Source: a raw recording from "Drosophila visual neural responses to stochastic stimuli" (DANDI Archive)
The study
The authors alter ion channel expression in single cell types of the fly motion-detection circuit to ask how input timing sets the speed tuning of the direction-selective T4 and T5 cells. T4 receives excitation from Mi1 and Tm3 and inhibition from Mi4 and CT1.

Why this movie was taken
It is one of many recordings made to measure visual responses of individual cell types with and without channel manipulations; this excerpt was not chosen for its content. A living female fly expresses the bacterial sodium channel NaChBac in Tm3. The single panel shows GCaMP6f fluorescence in Tm3 neurons of the optic lobe (brighter when calcium rises; 930 nm excitation). Visual stimuli were used in the session, but what was shown during this clip and when is not stored. The clip has 195 frames, about 0.31 s apart (0 to 59.69 s), each averaging 4 raw frames, so faster changes are blurred. Times assume 13 Hz; the series header says 3 Hz, taken to be an error. Frames appear already motion-corrected (possible black margins or jumps), are smoothed by 1 px and enlarged 2x, with fixed contrast and no bleaching correction. Horizontal stripes or uniform flicker are probably stray stimulus light. Scale not recorded; orientation may be rotated or mirrored. Layers are not labelled.

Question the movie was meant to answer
Does calcium fluorescence in these Tm3 neurons change over the clip and, if so, where and with what time course?

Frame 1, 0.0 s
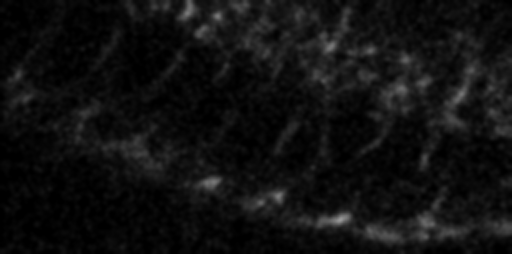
Tm3 neurons carry brightness-increase (ON) signals through the fly's medulla. From other work, lamina cells, mainly L1, drive their dendrites in the outer medulla; each Tm3 then sends a neurite inward, probably releases acetylcholine onto T4 dendrites in the innermost medulla (layer M10) (PMC5435463), and continues to the lobula. The fine, roughly parallel processes here fit those columnar neurites. They link a broad, patchy zone, probably the outer arbors, to a thin curved band, probably the terminals near T4, though no layer marker confirms this.

These Tm3 cells also carry NaChBac, a voltage-gated sodium channel that inactivates 10-100 times more slowly than animal sodium channels. In many neurons it produces plateau-like depolarizations longer than 100 ms, yet in fly Kenyon cells it lowered excitability (PMC12487611), so its effect on Tm3 cannot be assumed. Either effect could change when or how strongly Tm3 excites T4, and so T4's speed tuning. GCaMP6f reports the calcium that follows depolarization, more slowly than the voltage itself.

At the start, calcium fluorescence is low and uneven: a few short segments of the thin band and some outer varicosities stand out, while most connecting neurites are faint. One frame cannot tell active cells from those with more indicator or more membrane in focus, so this may be rest or the tail of a response. Nothing in this fly alone can be credited to NaChBac.

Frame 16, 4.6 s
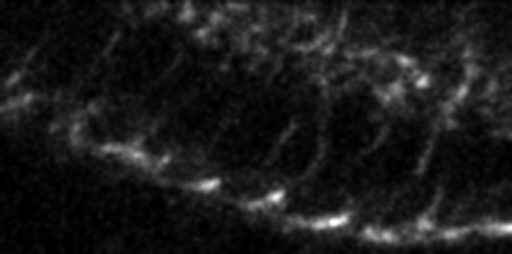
Tm3 neurons across many neighbouring columns have just raised their calcium together. Their signal first sank from the opening level to a low between about 1.5 and 3.4 s, so the first frame more likely caught the tail of an earlier response than rest. The inner band began to recover slightly by 3.7 s and reached nearly three times its low by 4.6 s. The presumed terminals make the largest bright area, but a pair of outer varicosities rises at least as much, to over three times its low, and the connecting neurites and outer arbors roughly double, about a third of a second behind the terminals.

Depolarization probably spread through each cell and opened voltage-gated calcium channels, which are typically concentrated at release sites; if so, acetylcholine release onto T4 would rise too. Such a shared onset suits a wide-field visual stimulus relayed through L1, but a spontaneous event amplified by NaChBac is possible. The tissue-free area beyond the band stays almost dark, which argues against stray light.

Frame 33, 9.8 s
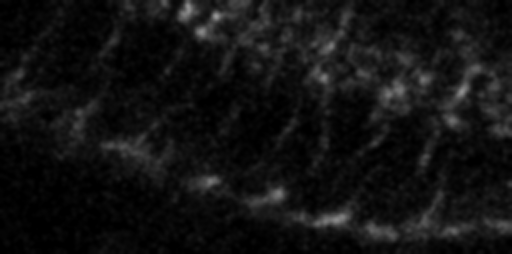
Tm3 neurons held their calcium high for about five seconds, then let it fall together. The presumed terminals did not sag steadily: they climbed slowly to a peak at 7.7 s, dipped in the single frame at 8.0 s and recovered to about 8.6 s. Connecting neurites kept gaining over the same plateau and were clearest around 7.7-8.6 s. The steepest drop came between 8.9 and 9.8 s across many columns.

GCaMP6f usually decays within about a second, so this plateau implies continued or repeated calcium entry rather than one brief event. In other work Tm3 responds rather transiently to light steps; repeated stimulation, such as flicker or motion, or depolarization prolonged by NaChBac could explain the duration. A control fly of this dataset without the channel shows plateaus of the same length, so NaChBac is not needed for it. The fall probably follows repolarization: calcium channels close and pumps and buffers clear calcium, which would reduce drive onto T4.

The outer arbors fall less uniformly. The paired varicosities drop with the terminals, while a neighbouring cluster, the wider arbor and the neurites reach half-fall about half a second later, which may reflect slower calcium clearance there.

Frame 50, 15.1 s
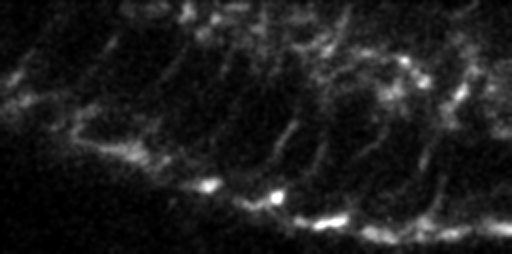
Tm3 neurons finished clearing calcium from the first response and then fired up a second shared one. The presumed terminals kept fading from 9.8 s, apart from a small flicker near 10.8 s, to a low at about 12.3-13.2 s. That tail is longer than GCaMP6f's own decay usually is, so calcium entry probably tapered off, or clearance was slow, rather than entry stopping at once. Most outer arbors dimmed too, so their uneven fall noted earlier was largely a lag.

Between 13.5 and 14.2 s terminals in many columns brightened together to about three times their low. They dipped at 14.5 s in the same frame as the outer arbors, then climbed further until 15.1 s, along with outer varicosities and neurites. A shared dip like that could be a brief gap in the drive or slight movement. The same terminal spots recover, so bleaching cannot explain the earlier dimming.

This onset follows the first by about 9.7 s and is again fast and shared. A repeating wide-field stimulus relayed through L1 is now more likely, though two events cannot exclude a spontaneous rhythm shaped by NaChBac. Either way, acetylcholine release onto T4 probably rises again.

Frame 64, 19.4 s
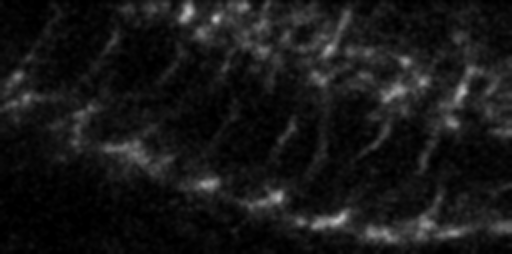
Tm3 neurons held a second shared calcium plateau for roughly 5 s, then began to end it abruptly. The presumed terminals fluctuated without declining, as high at 18.2-18.5 s as at 16.6 s, and first fell at 19.1 s, dropping further across many columns by 19.4 s. The paired outer varicosities fall in the same step, but the wider outer arbors and the connecting neurites trail by roughly 0.4 s, as they did last time. The neurites are still sharp, so lost focus alone does not explain the fall.

Both responses last about 5 s, and their onsets and falls recur at intervals of about 10 s. Such regularity favours an external drive, probably a wide-field stimulus that comes and goes, over spontaneous bursts, though its timing is not stored. Sustained or repeated input would keep calcium channels open, and the level plateau gives no sign of adaptation or of NaChBac inactivating. As the cells repolarize, their acetylcholine release onto T4 probably declines.

Several neurites again became clearest after the terminals rose, around 16.6-18.8 s, perhaps through slower calcium build-up there, though stimulus-linked movement is possible.

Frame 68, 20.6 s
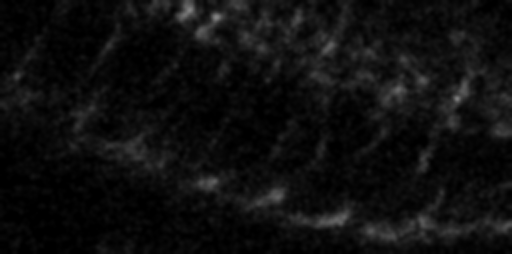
Tm3 neurons are clearing calcium throughout their length as the second response ends. After the drop at 19.4 s, the presumed terminals fade further over the next 1.2 s, and the outer varicosities dim over the same period. Several connecting neurites stay distinct until about 20.0-20.3 s and are mostly faint by 20.6 s, so calcium there may outlast the steepest terminal fall, in keeping with their late build-up.

Calcium channels have probably largely closed, leaving pumps, exchangers and buffers to lower calcium. The gradual loss over about a second is near GCaMP6f's own decay, so voltage may have fallen sooner than fluorescence. Acetylcholine release onto T4 would then already be reduced.

Clearance is uneven: terminals at one end of the band are nearly lost, while those in other columns and a few outer varicosities keep a visible signal. That remainder could be residual calcium, more indicator or better focus; a slight focus shift may add to the fading of the thin neurites.

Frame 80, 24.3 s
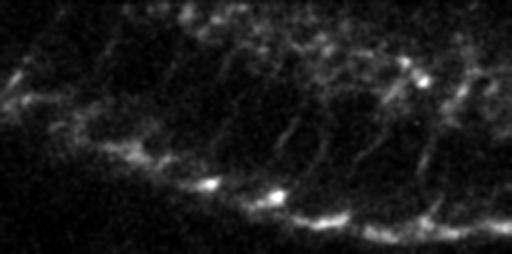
Tm3 neurons rested at low calcium for about three seconds, then began a third shared response. From 20.6 to 23.7 s the presumed terminals sank slightly further, apart from small flickers; by 24.3 s they had brightened sharply in columns along the whole band. The faint terminals at one end recovered too, so they had not simply lost their indicator.

Onsets now recur three times, 9.5-10 s apart, with roughly equal high and low phases. This strengthens the case for an alternating wide-field stimulus over a spontaneous NaChBac-shaped rhythm, though the stimulus record is missing. Renewed input through L1 probably depolarized the cells and reopened calcium channels, raising acetylcholine release onto T4.

Some outer varicosities rose just as steeply within the same 0.6 s, too fast here to order arbors and terminals. Others that stayed visible through the trough barely changed, which suggests they hold more indicator or respond weakly. Connecting neurites gained only modestly, as in earlier onsets.

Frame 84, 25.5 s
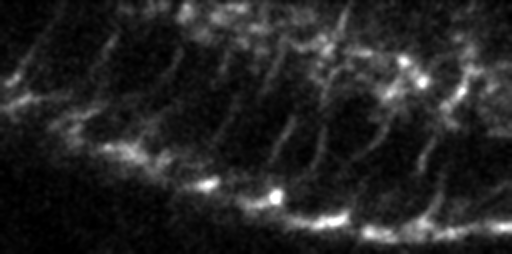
Tm3 neurons have reached their third calcium plateau, with signal still building along the rest of each cell after the terminals slow down. At 24.3 s the presumed terminals had made about three quarters of their rise; they gain the remainder by 24.9 s and then hold, although the brightest are near the display limit, which could hide a further rise. Connecting neurites were only about halfway at 24.3 s. They strengthen in many columns until about 25 s and then level off, and several outer branches and varicosities gain over the same interval.

The terminal-first order has now appeared in all three responses, with neurites and most outer arbors about 0.3-0.9 s later. Voltage should cross these short cells in milliseconds, so the lag probably reflects slower calcium accumulation where channels are sparser, perhaps with some diffusion, rather than slow electrical spread. Sodium entry through NaChBac could help hold the neurites depolarized, but one fly cannot show this.

Some neurites also sharpen and one outer branch newly appears, so a small focus shift may contribute to their gain. Steady terminal calcium suggests acetylcholine release onto T4 is being sustained.

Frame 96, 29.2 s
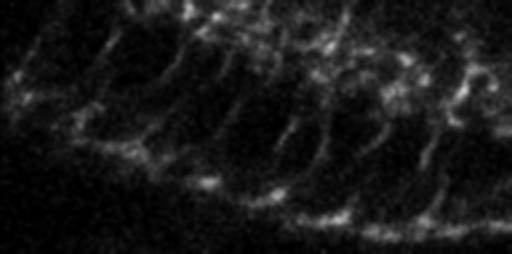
Tm3 neurons sustained their third shared calcium plateau until 28.9 s, then ended it together: by 29.2 s, one frame later, the presumed terminals had lost nearly half their signal. Within the plateau the terminals dipped around 25.8-26.5 s, recovered by 27.1 s and peaked at 27.4-27.7 s. That late peak argues against a steady decline through adaptation or NaChBac inactivation.

The fall comes about 9.7 s after the previous one and again ends roughly 5 s of high calcium, so this offset also fits a timed stimulus, probably the end of a visual pattern that had been supplying L1-relayed drive. The cells then probably repolarize, calcium channels close and acetylcholine release onto T4 declines.

Terminals and the brightest outer varicosities lose the most signal in the same step, while several connecting neurites remain distinct and keep about three quarters of theirs. This repeats the slower neurite decay and argues against general loss of focus, although altered detail in the outer arbors suggests a small focus shift.

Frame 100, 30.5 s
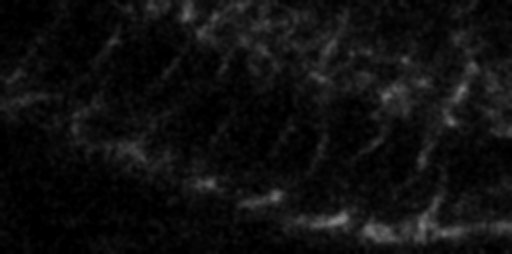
Tm3 neurons are clearing calcium from the third response along their whole length, and the outer arbors now lose proportionally more than many of the presumed terminals. Terminal signal declines gradually over 1.3 s, whereas the outer varicosities fade unevenly: several dim by 29.5 s, but a prominent cluster stays bright until 29.8 s and drops by 30.2 s. That cluster therefore probably carries a real, slower-clearing calcium signal rather than only extra indicator, although its changing detail suggests some focus shift.

Pumps, exchangers and buffers are probably removing calcium after channel closure; differences in local calcium load or clearance capacity could explain the staggered decay. Sodium entering through NaChBac might slow sodium-calcium exchange, but that is a guess.

Neurites in several columns fade, while a few stay traceable. Terminals at one end again sink nearly to background, repeating the previous trough, so that unevenness is reproducible. Acetylcholine release onto T4 has probably already fallen.

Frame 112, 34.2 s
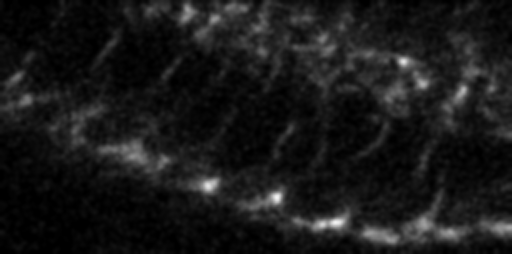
Tm3 neurons cleared the rest of the third response, reached their lowest calcium at about 32.3 s, and then began a fourth shared response. The presumed terminals recovered slightly by 32.6-33.2 s, climbed from 33.5 s and brightened sharply by 34.2 s in columns along the whole band, including those that had sunk nearly to background.

This steep onset again comes about 10 s after the last, fitting a timed wide-field stimulus that renews L1-relayed depolarization. Calcium channels probably reopen, raising acetylcholine release onto T4. The small early recovery resembles the one before the first response; it may reflect recovering baseline activity, or a slight focus shift, since some neurites reappear with it.

Several outer varicosities and connecting neurites also rise, mostly in the last step. By 34.2 s the terminals have made about two thirds of their rise and the neurites just under half, a lag of roughly 0.3 s like that of the third onset, while the paired varicosities trail the terminals by about 0.1 s. One outer cluster stays visible through the trough and hardly changes, probably because it holds more indicator or responds weakly.

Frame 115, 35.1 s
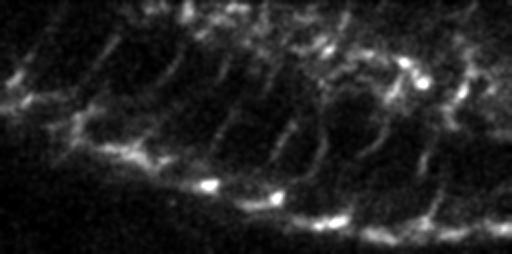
Tm3 neurons reach the plateau of their fourth response, with calcium rising in the terminals, neurites and outer arbors alike. The presumed terminals make the last third of their rise between 34.2 and 35.1 s, with the brightest near the display limit. Two neighbouring outer varicosities gain more over the same 0.9 s, brightening by some 70%, and the slender bridge between them fills in.

Several connecting neurites also become more continuous, one now traceable almost to the inner band. The neurites and most outer arbors make over half of their rise here, so they again level off after the terminals. Fewer calcium channels per volume or slower clearance could make calcium accumulate longer in arbors and neurites; prolonged depolarization through NaChBac might add to this, but cannot be tested in one fly.

Focus contributes too: an adjacent outer branch is crisp at 34.5 s, blurred at 34.8 s and crisp again at 35.1 s, so its gain is less trustworthy than that of the varicosities. Acetylcholine release onto T4 is probably being sustained.

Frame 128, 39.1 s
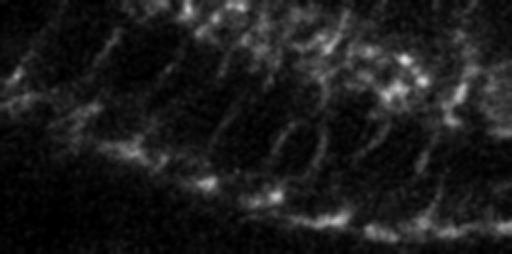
Tm3 neurons sustained their fourth calcium plateau for about 4 s after 35.1 s, then ended it together just before 39.1 s. The presumed terminals eased slightly from 38.2 s, dipped at 38.5 s and recovered at 38.8 s; the lasting fall is the steep drop across many columns between 38.8 and 39.1 s. Before that the brightest changed little, though display saturation could hide a small sag; the weaker terminals at one end dipped around 36.9 s and partly recovered.

This fourth offset comes about 10 s after the third and ends some 5 s of high calcium, again fitting a timed withdrawal of L1-relayed drive. The cells are probably repolarizing and closing calcium channels, so acetylcholine release onto T4 likely declines while residual calcium is still being cleared.

The two outer varicosities that gained most at the onset are dimming too, but connecting neurites, strong throughout the plateau, remain traceable, again in keeping with slower calcium decay there. Next to those varicosities, a cluster becomes more distinct as they fade; since outer detail shifts elsewhere too, this is probably focus rather than new calcium entry.

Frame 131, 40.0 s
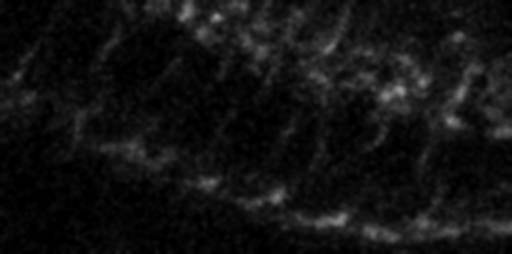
Tm3 neurons are clearing calcium from the fourth response along their whole length. The two outer varicosities that filled late lose much of their signal within 0.3 s of 39.1 s. By 40.0 s one is nearly lost in the background and the other is only a faint spot. The adjacent cluster dims in the same first step, then stays fairly steady.

This steep loss weakens slow clearance as the reason those varicosities filled late; gradual calcium entry fits better, although shifting local detail suggests that focus exaggerates the drop.

The presumed terminals dim by 39.4 s, recover slightly at 39.7 s and end lower, so the rebound is probably flicker or movement rather than renewed entry. Several connecting neurites remain traceable until 39.7 s and are fainter at 40.0 s, as in earlier decays. Pumps, exchangers and buffers are probably removing calcium after channel closure, with acetylcholine release onto T4 already reduced. No NaChBac effect can be isolated here.

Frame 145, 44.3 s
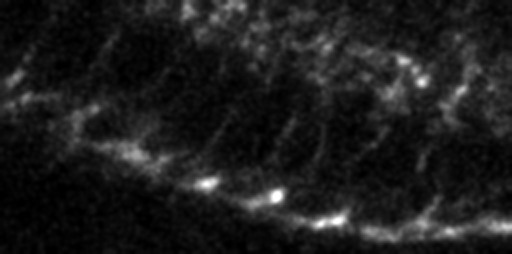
Tm3 neurons cleared the fourth response to a low near 42.8 s, then launched a fifth shared one. The presumed terminals began recovering by 43.7 s, most clearly at one compact spot, and brightened sharply by 44.3 s in columns along the whole band, again including those that had nearly vanished.

This onset follows the last by about 10 s, so five rises now fit a timed wide-field stimulus that renews L1-relayed depolarization, although the stimulus record is missing. Calcium channels probably reopen, raising acetylcholine release onto T4. The modest signal at 43.7 s may simply be the start of this rise, blurred by frame averaging; similar early recoveries need not be separate baseline activity.

A pair of outer varicosities, probably those that filled late last time, is already bright at 44.3 s, while the cluster beside them recovers only partly. Their late filling is therefore not consistent, and focus may have contributed. Several connecting neurites also reappear, still much weaker than the terminals.

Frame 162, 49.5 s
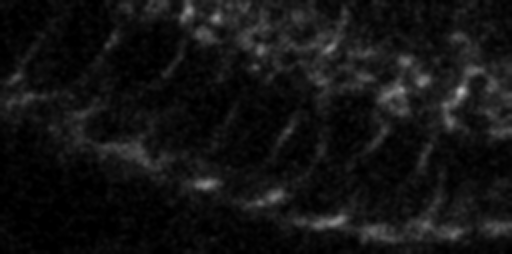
Tm3 neurons sustained their fifth calcium plateau for nearly 5 s, then ended it together between 48.9 and 49.5 s. The presumed terminals dipped a little after 44.3 s, rose to their highest around 46.5-47.1 s and eased by 48.0 s. They then dipped sharply at 48.3-48.6 s but came back to most of their plateau level at 48.9 s, so the lasting fall started only after that. The outer arbors shared this dip and recovery, which could mean a brief gap in the drive or slight movement. The lasting fall comes about 10 s after the fourth, again fitting a timed loss of L1-relayed drive. The cells probably repolarize and close calcium channels, so acetylcholine release onto T4 likely declines.

Connecting neurites in many columns strengthened until 46.8-47.1 s, proportionally more than the terminals, which had been near plateau since 44.3 s. Many remain traceable at 49.2 s and weaken by 49.5 s, so slower calcium build-up and loss there is a repeated pattern.

The paired outer varicosities dim strongly by 49.5 s while the adjacent cluster stays distinct. This contrast also appeared as the fourth response ended, so slower local clearance or stimulus-locked movement is as plausible as focus. Nothing here can be tied to NaChBac.

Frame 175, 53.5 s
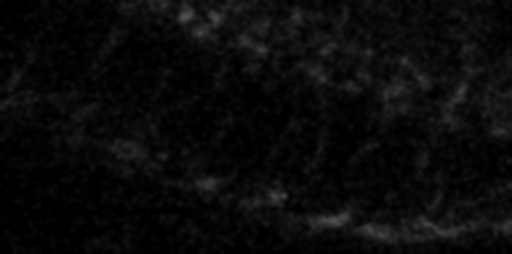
Tm3 neurons are finishing calcium clearance from their fifth response and settling into a low-calcium state, with no sixth rise yet. Outer structures still distinct at 49.5 s lose signal in stages: one bright branch holds until 50.2 s while its neighbouring cluster is already dimming, then drops by 50.8 s. Their late loss supports slower local clearance after the fifth response, although changing fine detail means focus still contributes.

The presumed terminals fade most from 49.5 to 50.8 s, then change little until about 52.9 s and are slightly dimmer at 53.5 s. Connecting neurites become faint or intermittent. The fast part is near GCaMP6f's own decay; the slower tail probably reflects buffered calcium being pumped out, or weak residual entry, which NaChBac could prolong but this clip cannot show.

Acetylcholine release onto T4 is probably near its resting level. Earlier onsets came about 10 s apart, so the next would be due at roughly 54 s; continued quiet here still fits a timed stimulus.

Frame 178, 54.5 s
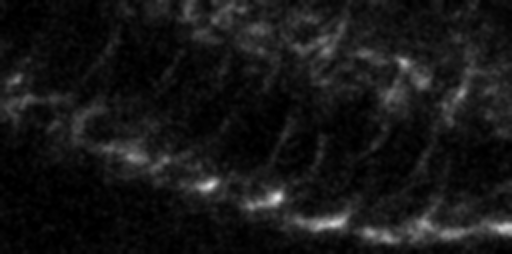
Tm3 neurons have begun a sixth shared calcium rise, close to the predicted time of about 54 s and roughly 10 s after the fifth. This recurrence further favours a timed wide-field stimulus relayed through L1 over a spontaneous rhythm, though the stimulus record is still missing.

The presumed terminals brighten in three steps, already modestly at 53.8 s and strongly by 54.5 s, in columns along the whole band. GCaMP6f can rise faster than this, so calcium probably keeps entering through channels held open by sustained depolarization. NaChBac could contribute, but that needs a control. The steps also support reading earlier weak pre-onset recoveries as the start of the response. Acetylcholine release onto T4 probably increases.

Some outer varicosities gain mainly between 54.2 and 54.5 s, after the terminals began rising, while others hardly change. Connecting neurites become clearest at 54.5 s, but one fades at 54.2 s before returning, so small focus shifts make their timing less certain.

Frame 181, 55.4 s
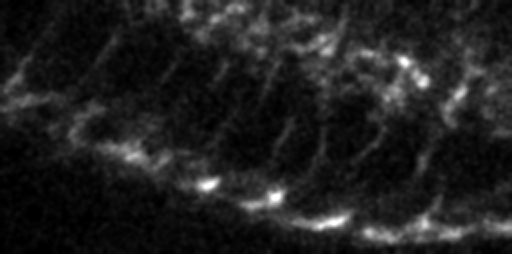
Tm3 neurons carry their sixth response to its plateau, with terminals, neurites and outer arbors all still gaining calcium. The presumed terminals had made only about two thirds of their rise by 54.5 s; they weaken slightly at 54.8 s, then climb by roughly half again to reach plateau level by 55.4 s. The paired outer varicosities brighten progressively from 54.8 to 55.4 s, nearly doubling, and the bridge between them fills in, much as in the fourth response. Late filling therefore recurs, though not in every response. Gradual calcium entry during sustained L1-relayed depolarization could explain it, perhaps because channels are sparser there; a NaChBac contribution remains untested. One varicosity also changes from diffuse to compact, so focus probably exaggerates its gain.

Because several connecting neurites stay distinct or become more continuous during the terminal dip at 54.8 s, slight movement is more likely than a real pause in calcium entry. By 55.4 s neurites are traceable in more columns and have gained about half again since 54.5 s, in keeping with their usual slower build-up. Acetylcholine release onto T4 is probably rising toward its plateau.

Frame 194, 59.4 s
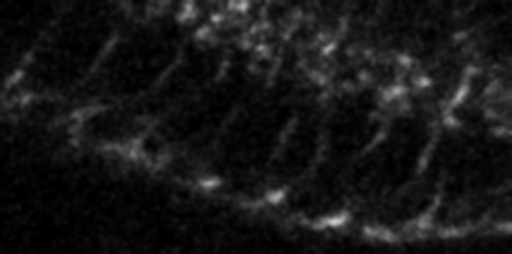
Tm3 neurons sustained their sixth calcium plateau to about 59.1 s, then ended it together by 59.4 s. The presumed terminals were brightest around 56.0-56.6 s, sagged at 57.5-57.8 s, recovered at 58.2 s, eased again by 58.8-59.1 s and then fell steeply across many columns. Connecting neurites strengthened while terminals were already high, clearest around 56.3-57.2 s and again at 58.5 s, and several remain traceable at 59.4 s. The paired outer varicosities lose half of their signal over the last second, while the adjacent cluster stays distinct, as after earlier responses; changing outer detail means focus still contributes.

This offset again follows the last by about 10 s. The cells are probably repolarizing as L1-relayed drive is withdrawn, closing calcium channels and reducing acetylcholine release onto T4.

Tm3 calcium therefore changes repeatedly here: six shared rises about 10 s apart, each lasting about 5 s, brightest in the terminals but about threefold or more in every compartment. A timed wide-field stimulus fits best. A control fly without NaChBac shows the same cycle, so the channel is not needed for it, though its effect on size or timing cannot be judged from one fly each.

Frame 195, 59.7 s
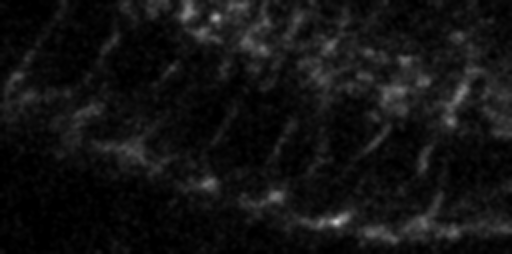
Tm3 neurons are still clearing calcium from the sixth response when the clip ends, and this last 0.3 s shows the loss most clearly in the outer arbors. Several compact outer varicosities and the cluster among them dim together, so outer clearance is under way even where signal had outlasted the first terminal fall. The presumed terminals also weaken in several columns, although one stays fairly bright.

Pumps, exchangers and buffers are probably removing calcium after channel closure, with GCaMP6f's own decay setting part of the pace; acetylcholine release onto T4 has probably already dropped.

Connecting neurites do not fade uniformly: one beneath the cluster becomes traceable over a longer stretch while others break up or shorten. Calcium is unlikely to rise in one neurite during a shared decay, so slight movement or focus change probably explains this, and may exaggerate the arbor dimming. The clip stops before the trough, so full recovery from this response is not seen.

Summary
Tm3 neurons relay brightness increases from L1 and other lamina inputs to T4. Depolarization opens calcium channels in their terminals, which probably release acetylcholine (PMC5435463). NaChBac inactivates slowly and often prolongs depolarization, although it lowered excitability in fly Kenyon cells (PMC12487611). These steps come from other work; the movie shows only calcium.

Calcium first sank, then rose together across neighbouring columns six times, reaching half height near 4.2, 13.9, 24.0, 34.0, 44.0 and 54.3 s. Each high phase lasted about 5 s and ended near 9.2, 19.5, 29.2, 39.1, 49.2 and 59.3 s, followed by a fast fall and a slower tail. The presumed terminals were brightest, but the proportional rise was similar, mostly two- to fourfold, in terminals, neurites and outer arbors, and about fivefold in a pair of outer varicosities. Neurites and most outer arbors rose about 0.2-0.9 s after the terminals and fell about 0.1-0.5 s later. The response recovered each time, without run-down. The 10 s repeat best fits a timed wide-field stimulus relayed through L1. Acetylcholine release onto T4 probably rose and fell with it, but was not measured.

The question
Yes: Tm3 calcium fluorescence changes, and the movie answers where and when clearly, but the cause only partly. Six shared rises recur every 10 s, about 5 s high and 5 s low, in all visible compartments. Terminal onset takes about 0.5-1.2 s. The low state at 32.3 s against the plateau at 35.1 s shows the contrast; 49.5 and 59.7 s show incomplete decay. Nearly dark tissue-free areas argue against stray light, and repeated recovery excludes bleaching as the cause. A control fly of this dataset without NaChBac shows the same 10 s cycle, and there the background light flickers more during the high phases, which supports stimulus locking and shows that NaChBac is not needed for the rhythm or the plateau. Layer identity, the stimulus itself and any NaChBac effect on size or timing remain unproven. Small focus shifts and single-frame dips limit confidence in fine arbor changes.

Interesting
1. Terminal calcium stays high for about 5 s, although Tm3 is reported to respond rather transiently. The control fly does the same, so a flickering or moving stimulus is more likely than NaChBac. I am sure of the plateau, fairly sure that NaChBac is not required. Test: voltage imaging with single light steps and flicker in control, NaChBac and non-conducting-channel flies.

2. Neurites and most outer arbors build and lose calcium later than terminals in every onset and in the five complete falls. A second NaChBac fly shows a smaller lag; the control fly shows no consistent onset lag, but the layers may not match. This could reflect sparser calcium channels, slower clearance or the added channel. Moderately sure of the lag, unsure of its cause. Test: faster volumetric imaging with a calcium-insensitive reference fluorophore in several flies per genotype.

3. Neighbouring outer structures differ: after the first five plateaus paired varicosities reached half-fall about 0.3-0.8 s before an adjacent cluster, and the sixth began the same way. They could be different cells or compartments with separate calcium handling. Moderate confidence, since movement could contribute. Test: sparse labelling of single Tm3 cells with the same reference channel, plus local stimuli to map each structure's receptive field.

